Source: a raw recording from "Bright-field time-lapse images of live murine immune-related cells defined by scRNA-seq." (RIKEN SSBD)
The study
The depositors filmed single live mouse cells without labels, isolated each with an automated cell picker, and assigned its type by single-cell RNA sequencing. One set covers three cell lines (T cell, leukemia, hematopoietic progenitor); another covers primary blood CD4+ T, CD8+ T and B cells.

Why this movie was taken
It is one recording of many in a collection pairing live images with sequencing-defined cell types, and was not chosen for a particular event. This cell was assigned to the leukemia line; the three lines were apparently imaged as a mixture (inferred from the file name). No treatment, stimulus or control is recorded; medium, temperature and substrate are unknown. Greyscale bright field, 20x objective, one focal plane: brightness is optical contrast and depends on focus, with no marker. Single panel, 30 frames, 1 min apart, 0 to 29 min. The field is 32 x 32 µm (0.08 µm per displayed pixel, enlarged 4x from 100 x 100 pixels), with fixed contrast and no frames averaged or dropped. The crop appears to be re-centred on the cell in each frame, so travel across the dish cannot be read, and background objects may shift. Any other cell in view is of unknown type.

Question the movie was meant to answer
What do the shape, outline and internal texture of a single live cell of this type look like over about half an hour, and do they change?

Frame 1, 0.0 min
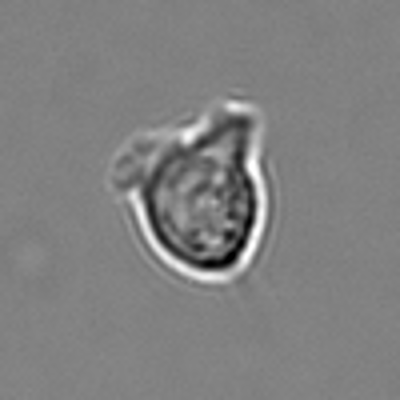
This is a single mouse leukemia-line cell, a blood cell that keeps dividing and usually grows loose or weakly attached. A large nucleus typically fills most of such a cell, with a thin layer of cytoplasm holding mitochondria, vesicles and granules. Its shape is set by the actomyosin cortex under the membrane. Cortical tension rounds the cell up, whereas local actin polymerization, or pressure where the cortex weakens, pushes out protrusions. With no stimulus recorded, the movie asks how far this balance reshapes the cell in half an hour.

At the start the cell is polarized rather than round. The body, about 9 µm wide inside its bright optical rim, has a smooth, tightly curved margin on one side, while the opposite side draws out into a blunt, tapered projection. Beside the projection, a flatter, low-contrast lobe with a few darker spots spreads from the flank; it is probably a thin lamella or a cluster of blebs, though attached debris or a fragment of another cell is possible. Dark granules gather near the rounded end, and the mottled interior probably combines nuclear texture with organelles. The sharp, unbroken edge suggests an intact membrane. One frame cannot show which end leads, or whether either protrusion is growing or retracting.

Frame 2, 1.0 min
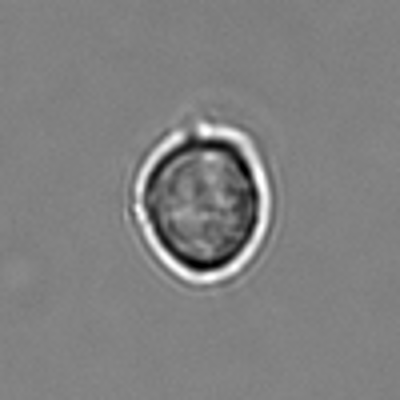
The cell has pulled in both protrusions and rounded up within a minute. The tapered projection is gone, leaving only a slight shoulder, and the flank lobe no longer spreads from the side. The cell is now a compact oval about 9 by 10.5 µm, shortened by roughly 2 µm along its long axis. Actomyosin contraction, together with actin disassembly in the protrusions, could do this in that time, with cortical tension then smoothing the outline. The cell could instead have rolled so that a protrusion points along the viewing axis.

The lobe's quick loss favours a dynamic lamella or blebs, though debris could also have drifted off. A very faint veil beyond the margin where the projection was, next to a small gap in the rim, may be a residual thin protrusion. The dark granules are less distinct, probably because the rounder cell is thicker and its contents moved relative to focus, so granule loss cannot be inferred.

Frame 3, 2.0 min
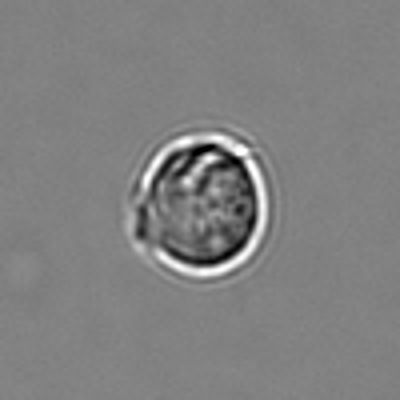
The cell stays compact but is not at rest: a low, broad bulge now pushes out of one flank while the rest of the outline becomes rounder. The bulge spans about 4 µm and rises about 1 µm, at or near a slight irregularity in the rim a minute ago. Its weak edge contrast suggests it is thinner than the body. It could be a bleb, where pressure pushes membrane out over a weakened cortex, or a short actin-driven lamella; one frame per minute cannot separate them.

The gap and faint veil at the former projection side are gone, consistent with a last thin remnant being withdrawn. Curved ridges have appeared just inside that margin, probably surface folds left by retraction, though an indented nucleus is possible. Dark granules are distinct again on the side opposite the bulge, supporting the view that they had only left focus. Rolling of the cell could contribute to all of these shifts.

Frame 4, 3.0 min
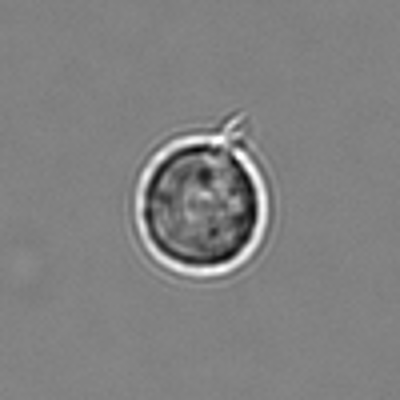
The cell has withdrawn the flank bulge and rounded almost completely, while putting out a small, spiky protrusion from the margin where the tapered projection used to be. A continuous, smooth rim now crosses the bulge site, so that protrusion lasted no more than about two minutes. Recovery of the cortex beneath a bleb, which in other cells retracts over one to two minutes [PMC4632591], or collapse of a short lamella would fit equally well.

The new structure has two prongs sharing one base, the longer reaching about 3 µm from the cell edge. They could be actin-bundled filopodia, the edges of a thin ruffle seen side-on, or retraction fibres still anchored to the dish. A bright point with a faint tick lay on the rim near here a minute ago, so this may be growth of an existing protrusion.

The curved ridges have gone, which favours transient surface folds over an indented nucleus. Dark granules now appear at new positions, including near the spike base; transport, rolling or refocusing could explain this.

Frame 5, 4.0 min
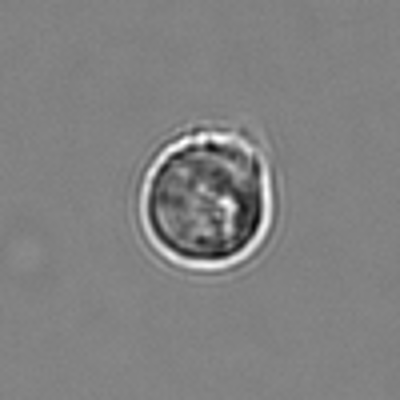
The cell has replaced the forked spike with a broader, low swelling of the same margin, so this side remains its most active region. The prongs are gone within a minute, by withdrawal, detachment or folding into the swelling. The margin there is now a squared shoulder with a beaded rim and a small notch, while the opposite side stays smooth and round.

Inside the shoulder, a curved line separates a pale cap, roughly 2 µm deep, from the granular body. The cap probably is organelle-poor cytoplasm in a bleb or a ruffle folded back over the cell; the uneven rim slightly favours a ruffle. The line could be the old cortex or the nuclear edge. Its return here weakens my earlier preference for transient folds over a nuclear contour.

A bright, bent structure beside a darker band now marks the interior near the adjoining flank. It could be a surface fold or displaced organelles, and rolling or refocusing may have revealed it.

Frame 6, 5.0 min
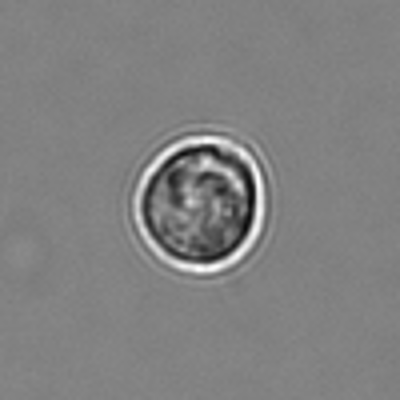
The cell is drawing its active margin back in and is now nearly round, about 9 by 9.5 µm. The squared shoulder has become a rounded curve and the beaded rim has smoothed. A small step just inside the rim probably marks where the last of the swelling is being absorbed or remains folded. Renewed cortical tension after a bleb or collapse of a ruffle could do this within a minute.

The pale arc beneath that margin persists, brighter and now running close along the rim, so the cap appears narrower. Its survival while the swelling retracts somewhat favours a nuclear contour or a lasting surface fold over an old cortex left under a bleb, which in other cells is dismantled as a new one forms [PMC12699424].

Inside, the bright bent structure is no longer distinct, and dark patches lie in new places beneath the arc and on its other side. Organelle movement, rolling or refocusing could explain this, and rolling could also hide a remaining protrusion.

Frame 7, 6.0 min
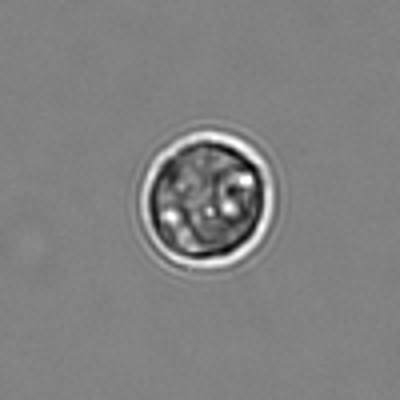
The cell holds its rounded form at about 9 by 9.5 µm, but its internal texture is reorganized within a minute. The step along the active margin is gone, completing that retraction, although a slight corner remains there and a shallow nick has appeared on the adjoining rim.

Three bright spots about 1 µm across, a smaller one and a compact dark spot now stand out, with curved dark lines dividing the interior. The spots could be vesicles, vacuoles or lipid droplets, or small blebs and ruffle tips on the upper or lower surface acting as tiny lenses. Their sudden, scattered appearance makes rolling or a focus change more likely than new organelles forming; surface activity moving onto the cell's faces is also possible.

The pale arc has vanished, so its persistence at 5 min was weaker evidence for a nuclear contour than I suggested. The new lines could be nuclear edges or membrane folds.

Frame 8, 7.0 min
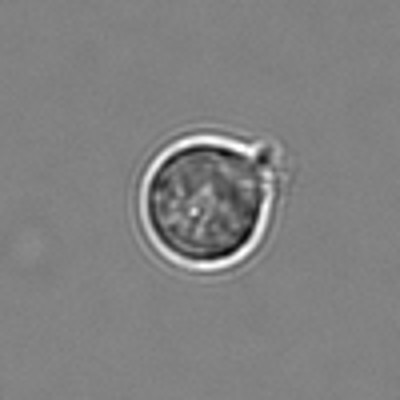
The cell is concentrating its visible surface activity in one patch again: a small, knobby protrusion has formed within a minute at or near the slight corner left on the rim, while the rest of the body is a smooth circle about 9.3 µm across. The protrusion reaches roughly 2 µm outward, with a dark core, and the adjoining 2 to 3 µm of rim is broken into beads with faint texture beyond. This irregular form suggests a ruffle or a cluster of small folds driven by actin more than one smooth bleb, though small blebs remain possible.

The large bright spots are gone, leaving a fine mottle and one small spot that may be the earlier small one, shifted. Their loss favours surface lenses or a focus effect over lasting vacuoles or lipid droplets. One spot lay just inside this margin, so rolling may have carried an existing surface fold into profile instead of a new one growing. A thin arc now follows the opposite rim, possibly a nuclear edge or an optical fringe.

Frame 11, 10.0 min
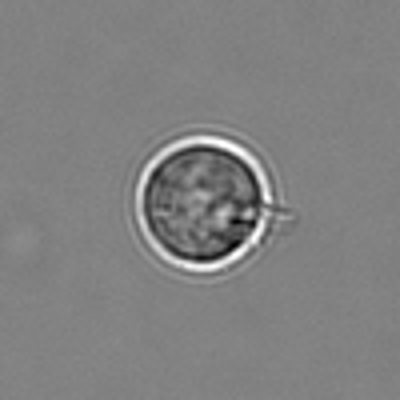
The cell has absorbed the knobby protrusion and now extends a thin spike from a different point on the same side, about 3.5 µm along the rim. The knob was gone by 8 min, leaving a short dark fold just inside the margin. By 9 min only a small nick remained nearby, and the rim has since smoothed. The spike itself appeared within the last minute, but the rim close to its base was already faint and broken at 8 min, so this point was probably disturbed before the spike grew. The spike reaches about 3 µm from the cell edge, while the body stays a circle about 9.3 µm across.

The narrow, straight form suggests an actin-bundled filopodium or a ruffle seen edge-on more than a bleb; a retraction fibre is also possible. Bright and dark patches just inside its base may be a surface fold continuous with it, or displaced organelles.

The small bright spot became ring-like and shifted about 2 µm toward the opposite rim by 9 min. That suggests a lasting vesicle or granule, carried by transport or rolling, though I cannot follow it confidently to 10 min.

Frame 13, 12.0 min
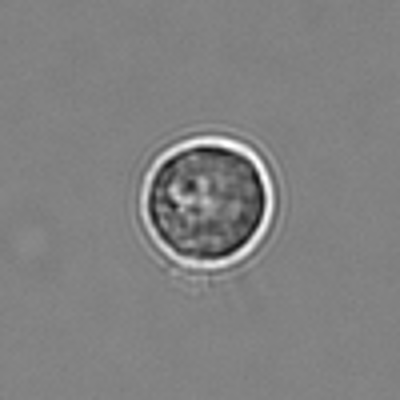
The cell retracts or folds away the spike within a minute, then puts out a faint, striated veil from a different margin, roughly a quarter turn from the spike. At 11 min a short dark streak indented the rim about a third of a turn the other way, probably a membrane fold, and by 12 min that rim was smooth. The veil reaches about 2.5 µm over some 3 µm of slightly flattened edge. Its weak contrast and fine ribs suggest a thin, actin-driven ruffle or lamella more than a bleb, though retraction fibres are possible.

These sites now span much of the outline, so my earlier picture of one stable active side looks too simple: activity may wander around the cortex, or rolling may bring one active patch to different edges.

The bright patches and dark lines inside at 11 min have given way to a cluster of dark and bright spots away from the spike side. Such rapid turnover fits rolling or surface folds better than organelle transport alone. The body stays about 9.2 µm across, so no lasting polarity or swelling is evident.

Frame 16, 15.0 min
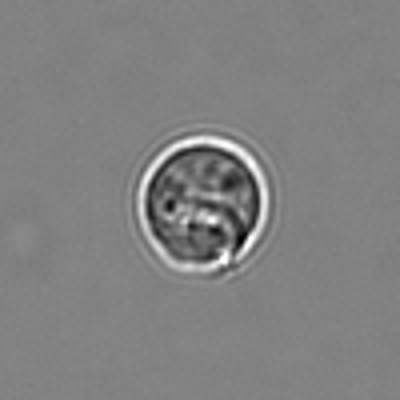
The cell is folding its surface more deeply than before, after another brief protrusion came and went. By 13 min the striated veil had gone and a small tuft broke the rim about a quarter turn away, with a bright patch just inside it. Two dark granules on the tuft side kept their places to within about 0.4 µm from 12 to 13 min, so the veil was more probably withdrawn, and the tuft newly made, than rolled out of and into view. By 14 min the tuft's rim was smooth again.

A dark streak then ran inward from a different part of the rim. By 15 min there is a stronger, curved band near the same place, about 5 to 6 µm long, ending at a bright notch in the margin. Beside it the margin bulges slightly as a low, squared lobe. The band probably is a membrane fold or the base of a ruffle or broad bleb lying over the cell's face; an indented nucleus is also possible. A cleavage furrow is unlikely, since the indentation is one-sided and the cell has not elongated.

The streak's apparent growth suggests a fold developing over at least a minute, though rolling could have exposed it. The body remains about 9.2 µm across, so the remodelling stays local.

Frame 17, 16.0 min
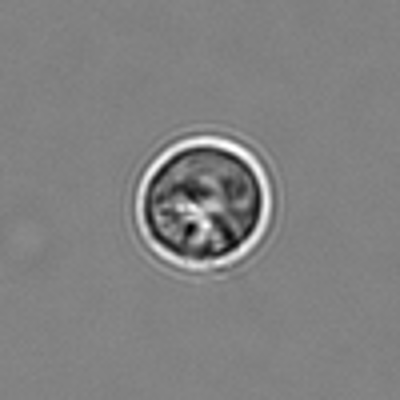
The cell has closed the notch and absorbed the squared lobe within a minute, returning to a nearly round outline about 9.2 µm across. Renewed cortical tension pulling a broad bleb or ruffle flush with the body would explain this. The rim now runs on across the notch, with only a faint weakening and slight texture just outside nearby. Such rapid closure argues further against a cleavage furrow, which would normally deepen.

The fold is not entirely gone. A straight dark streak about 2.5 µm long remains just inside the former notch, probably what is left of the curved band. Closer to the centre, bright patches, a compact dark spot and fine lines fanning toward the margin have appeared, along with a new dark arc above them. These look like pleats in membrane gathered on the cell's upper or lower face, as a collapsing ruffle might leave. Rolling could instead have carried the notch onto that face, and displaced organelles may add to the pattern.

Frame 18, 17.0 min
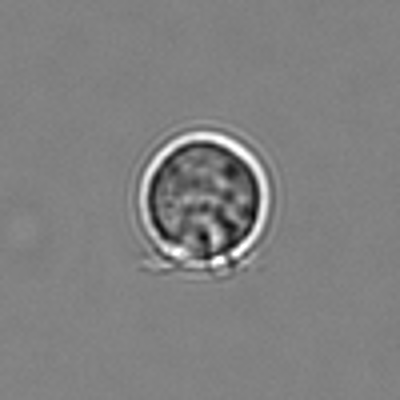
The cell has reopened its surface at the site it had just smoothed, spreading a thin, ragged protrusion from the margin where the notch closed. That margin is now slightly flattened over 4 to 5 µm, with bright beads and breaks in the rim. Faint wisps run nearly tangent to the body, the longer reaching about 3 µm to one side. Such thin, low-contrast edges suggest an actin-driven ruffle or lamella seen nearly edge-on more than a smooth bleb, though retraction fibres could look similar.

Inside, the bright patches and fanned lines have largely faded. The dark streak persists near its earlier place, while a compact dark spot, possibly the same one, lies about 1 µm closer to the active margin. Membrane gathered on the cell's face may therefore have unfolded into the protrusion, or slight rolling brought it into profile. The streak's persistence argues against a large roll and favours renewed activity at one cortical patch. Elsewhere the rim stays smooth and round.

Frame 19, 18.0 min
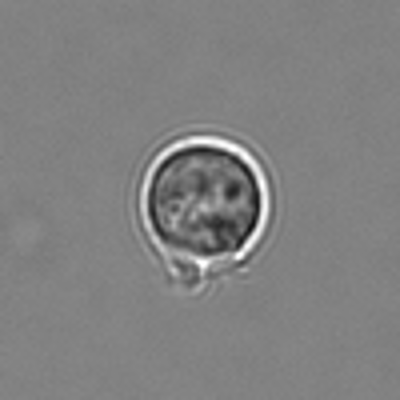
The cell has built the ragged edge into a larger, two-lobed protrusion at the same margin, so this patch has now stayed active for at least a minute instead of collapsing between frames. One lobe is about 2.5 to 3 µm wide and long with a grey, uneven interior; its neighbour is flatter, and a bright cleft divides them. The long wisp has gone, probably folded or drawn into the larger lobe, while a short tick remains beside the flatter one.

The body's dark edge still runs beneath both lobes. This could be cortex at the base of blebs, or simply the thick body ending where thin ruffles begin. The irregular outlines and continuity with the earlier ragged edge favour ruffles, though a bleb component is now more plausible.

The dark spot near this margin has gone, and a darker patch spreads around the former streak, consistent with folds opening into the protrusion or slight rolling. A large dark granule on the far side has moved about 1.5 µm toward the protrusion, which also allows some rolling or inward flow. The body is slightly narrower, about 9.0 µm instead of 9.2 to 9.3 µm earlier, so some cytoplasm may have passed into the lobes, although a small focus change could contribute.

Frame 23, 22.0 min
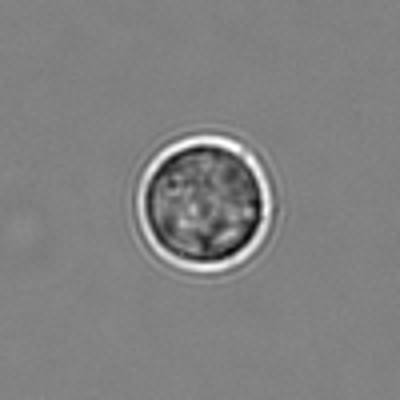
The cell first narrows its two-lobed protrusion, spreads it again and then withdraws it, ending as a smooth circle about 9.3 µm across. By 19 min the lobes have become one tapered spike about 3 µm long, with the neighbouring margin drawn into a corner. A large dark granule on the far side barely moved meanwhile, so the cell remodelled the protrusion more than it rolled. At 20 min the same corner carries a frayed, faint veil reaching about 3 µm. By 21 min only traces remain outside a closed rim, and by 22 min they are gone.

Narrowing and then fanning out fits a thin, actin-driven ruffle folding and reopening better than a bleb, so the bleb component I raised at 18 min looks less likely. From 19 to 22 min the cell's contents turn in the image plane by roughly 15° a minute, about 45° in all, yet the spike, veil and last traces keep nearly the same place on the outline. The active patch therefore did not travel with the contents; the interior may have turned beneath the cortex, or activity may have shifted along a turning surface. This patch stayed active for about three to four minutes before cortical tension probably reabsorbed it.

A nick and a bright spot now mark other parts of the rim, possibly new folds.

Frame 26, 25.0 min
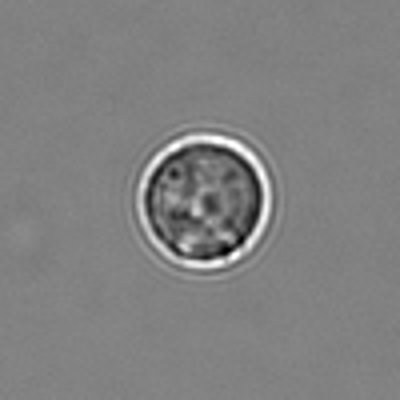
The cell puts out another thin protrusion and withdraws it within about two minutes, while its body stays a circle about 9.3 µm across. At 23 min a faint dot stands about 1.5 µm from the cell edge, where a bright patch and a trace of texture already lay at 22 min. That place is more than a quarter turn from the protrusion lost by 22 min, so it is a new site, probably already stirring as the old one fell quiet. By 24 min a stouter, oblique spike crosses the margin about 2 µm further round, probably an actin-driven ruffle seen edge-on. By 25 min it is gone, and another 3 µm along in the same direction the rim carries a bright bead over dark patches, probably folded membrane.

One dark granule on the opposite side stays in focus and shifts only about 1 µm around the cell, much less than the active site. This weakens rolling as the main explanation and favours activity travelling along the cortex, or separate bursts at neighbouring points. Rotation of the surface relative to the interior remains possible.

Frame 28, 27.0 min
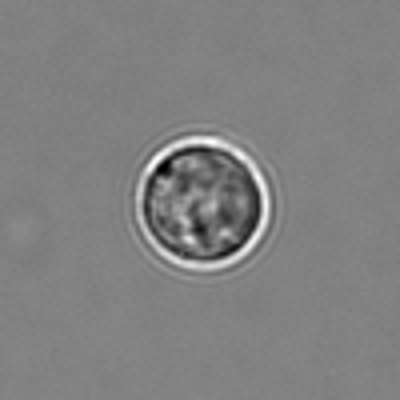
The cell smooths the folded margin of 25 min within a minute while a new surface disturbance appears about a third of the way around. At 26 min a curved line some 4 µm long lies about 3 µm inside that new margin. Bright and dark patches fill the region between, and a slight corner breaks the rim. This is probably a ruffle folded over the cell's face or the base of a broad bleb, although a nuclear edge is possible. By 27 min the line and corner are gone and the outline is a smooth circle again, about 9.3 µm across, so the folding left no lasting shape change.

The long jump makes a separate burst or rolling more likely than the steady travel along the cortex I suggested at 25 min. A dark thickening sits against the rim from 26 min and is about 1 µm wide by 27 min. It could be the earlier granule, which lay about 1 µm further inward at 25 min, moved out by transport or rolling, or a new dense fold. Wholesale change in the interior mottle keeps rolling plausible.

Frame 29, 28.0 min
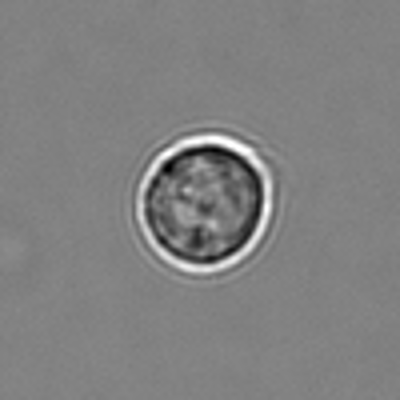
The cell starts another small disturbance at its edge after only about a minute of smoothness. A slight corner now breaks the rim about a quarter turn from the dark thickening, with a faint wisp reaching roughly 1 µm beyond it. This is probably the start of a thin, actin-driven ruffle, or the edge of one on the cell's face coming into profile. With so little material beyond the rim, a small bleb or retraction fibre is also possible.

The body also appears to move. Against a faint spot in the background, the cell had shifted by no more than about 0.6 µm in any minute since 6 min, but it now moves about 2 µm toward the new corner. If that spot is fixed to the dish, the cell is advancing toward its protrusion; drift of the spot or the stage could give the same result.

The dark thickening holds its place within the cell to within about 0.5 µm, and a dark patch on the opposite side of the body shifts only about 1 µm toward the rim. This makes a large roll over the last minute unlikely and favours new local cortical activity. The thickening's persistence slightly favours a granule over a short-lived fold. The rest of the mottle has changed and lost contrast, which organelle movement, unfolding of the surface or a small focus shift could explain.

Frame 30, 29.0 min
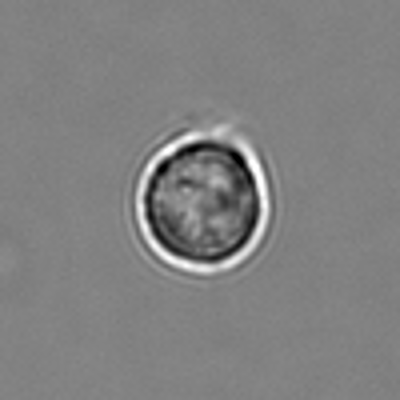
The cell ends the recording with its surface still active: the small disturbance of a minute ago has given way to a larger, thin protrusion about 2 µm along the rim. The margin there is drawn into a blunt corner, with a bright, oblique flap reaching about 2 µm from the cell edge and faint texture extending to roughly 3 µm. The earlier corner has smoothed into a flattened flank beside it. This probably is an actin-driven ruffle spreading along the cortex, or a separate burst nearby; a small bleb or retraction fibre is less easily reconciled with the ragged form. Against the same background spot the cell moves about another 1 µm, again roughly toward the protrusion, which fits a start of directed movement if the spot is fixed to the dish.

The dark thickening again barely moves within the cell, and a bright spot in the same half of the cell stays within about 0.5 µm, so a large roll is unlikely. A second dark thickening beside the protrusion may be folded membrane at its base. The far dark patch is no longer distinct, perhaps through refocusing.

Over the half hour, after its early rounding, the cell kept a body near 9.3 µm while short-lived protrusions came and went, with no lasting polarity or sign of division.

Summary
A cell like this sets its shape by balancing cortical actomyosin tension, which rounds it, against local actin polymerization or pressure, which pushes membrane out. At 0 min the cell was polarized, with a tapered projection and a flank lobe. By 1 min both had gone and the cell was a compact oval; by about 3 to 5 min it was nearly round. Contraction with actin disassembly probably did this, though rolling could have contributed.

The body then stayed near 9.3 µm, dipping to about 9.0 µm at 18 min, while small protrusions came and went: a forked spike at 3 min, a knob at 7, a spike at 10 and a faint veil at 12. A fold notched the margin at 15 min and closed by 16. The longest episode, from 17 to 21 min, went from ragged edge to two lobes, spike and frayed veil, then vanished by 22. Smaller bursts followed, and a flap was out at 29 min. Most were probably thin actin-driven ruffles; some could be blebs or retraction fibres. In other cells ruffles form within a minute [PMC11507850] and blebs retract over one to two [PMC4632591], so timing alone does not separate them here.

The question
The movie answers the question partly. The cell's shape changed once, from polarized at 0 min to compact at 1 min and nearly round by 5 min, and then stayed nearly circular to 29 min. Its outline kept changing locally, as the veil at 12 min, the lobes at 18 min and the flap at 29 min show, with smooth intervals such as 22 min. The interior mottle also changed, often within a minute (5 to 6 min), but one focal plane cannot separate organelle movement from surface folds, rolling or refocusing. One unlabelled cell cannot show what is typical of the leukemia line or distinguishes it from the others; three other leukemia-line recordings from the collection show cells that stay elongated in nearly every frame, so this rounded state is not shared by all of them.

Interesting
1. The cell lost its polarity within a minute but kept protruding. It may have switched from a migratory shape to unpolarized ruffling, perhaps after losing adhesion or raising contractility; in T cells, Rho/ROCK signalling set off by microtubule loss abolishes the stable front and rear [PMC2808253]. In the last two minutes it shifted about 3 µm, relative to a faint background spot, toward its new protrusions, so movement may have been resuming if that spot is fixed. I am confident of the shape change, but not of the cause. Filming earlier and longer, with an adhesion readout and a myosin inhibitor, would test this.

2. Protrusions arose around much of the rim, yet one patch stayed active for several minutes. From 19 to 22 min the contents turned about 45° while that patch kept its place until it vanished. Actin activity may wander or fire in bursts, partly independent of the interior. Granules that barely moved at 12 to 13, 18 to 19 and 28 to 29 min argue against large rolls then, so confidence is moderate. Faster 3D imaging of labelled actin and membrane, with Arp2/3 inhibition, would separate bursts, travel and rolling, and ruffles from blebs.

3. Folds and bright patches inside the outline came and went alongside protrusions, notably at 15 to 18 min. Gathered membrane may supply new ruffles; confidence is low. A membrane dye with volumetric imaging, plus a nuclear stain, would show whether folds unfold into protrusions or are nuclear contours.

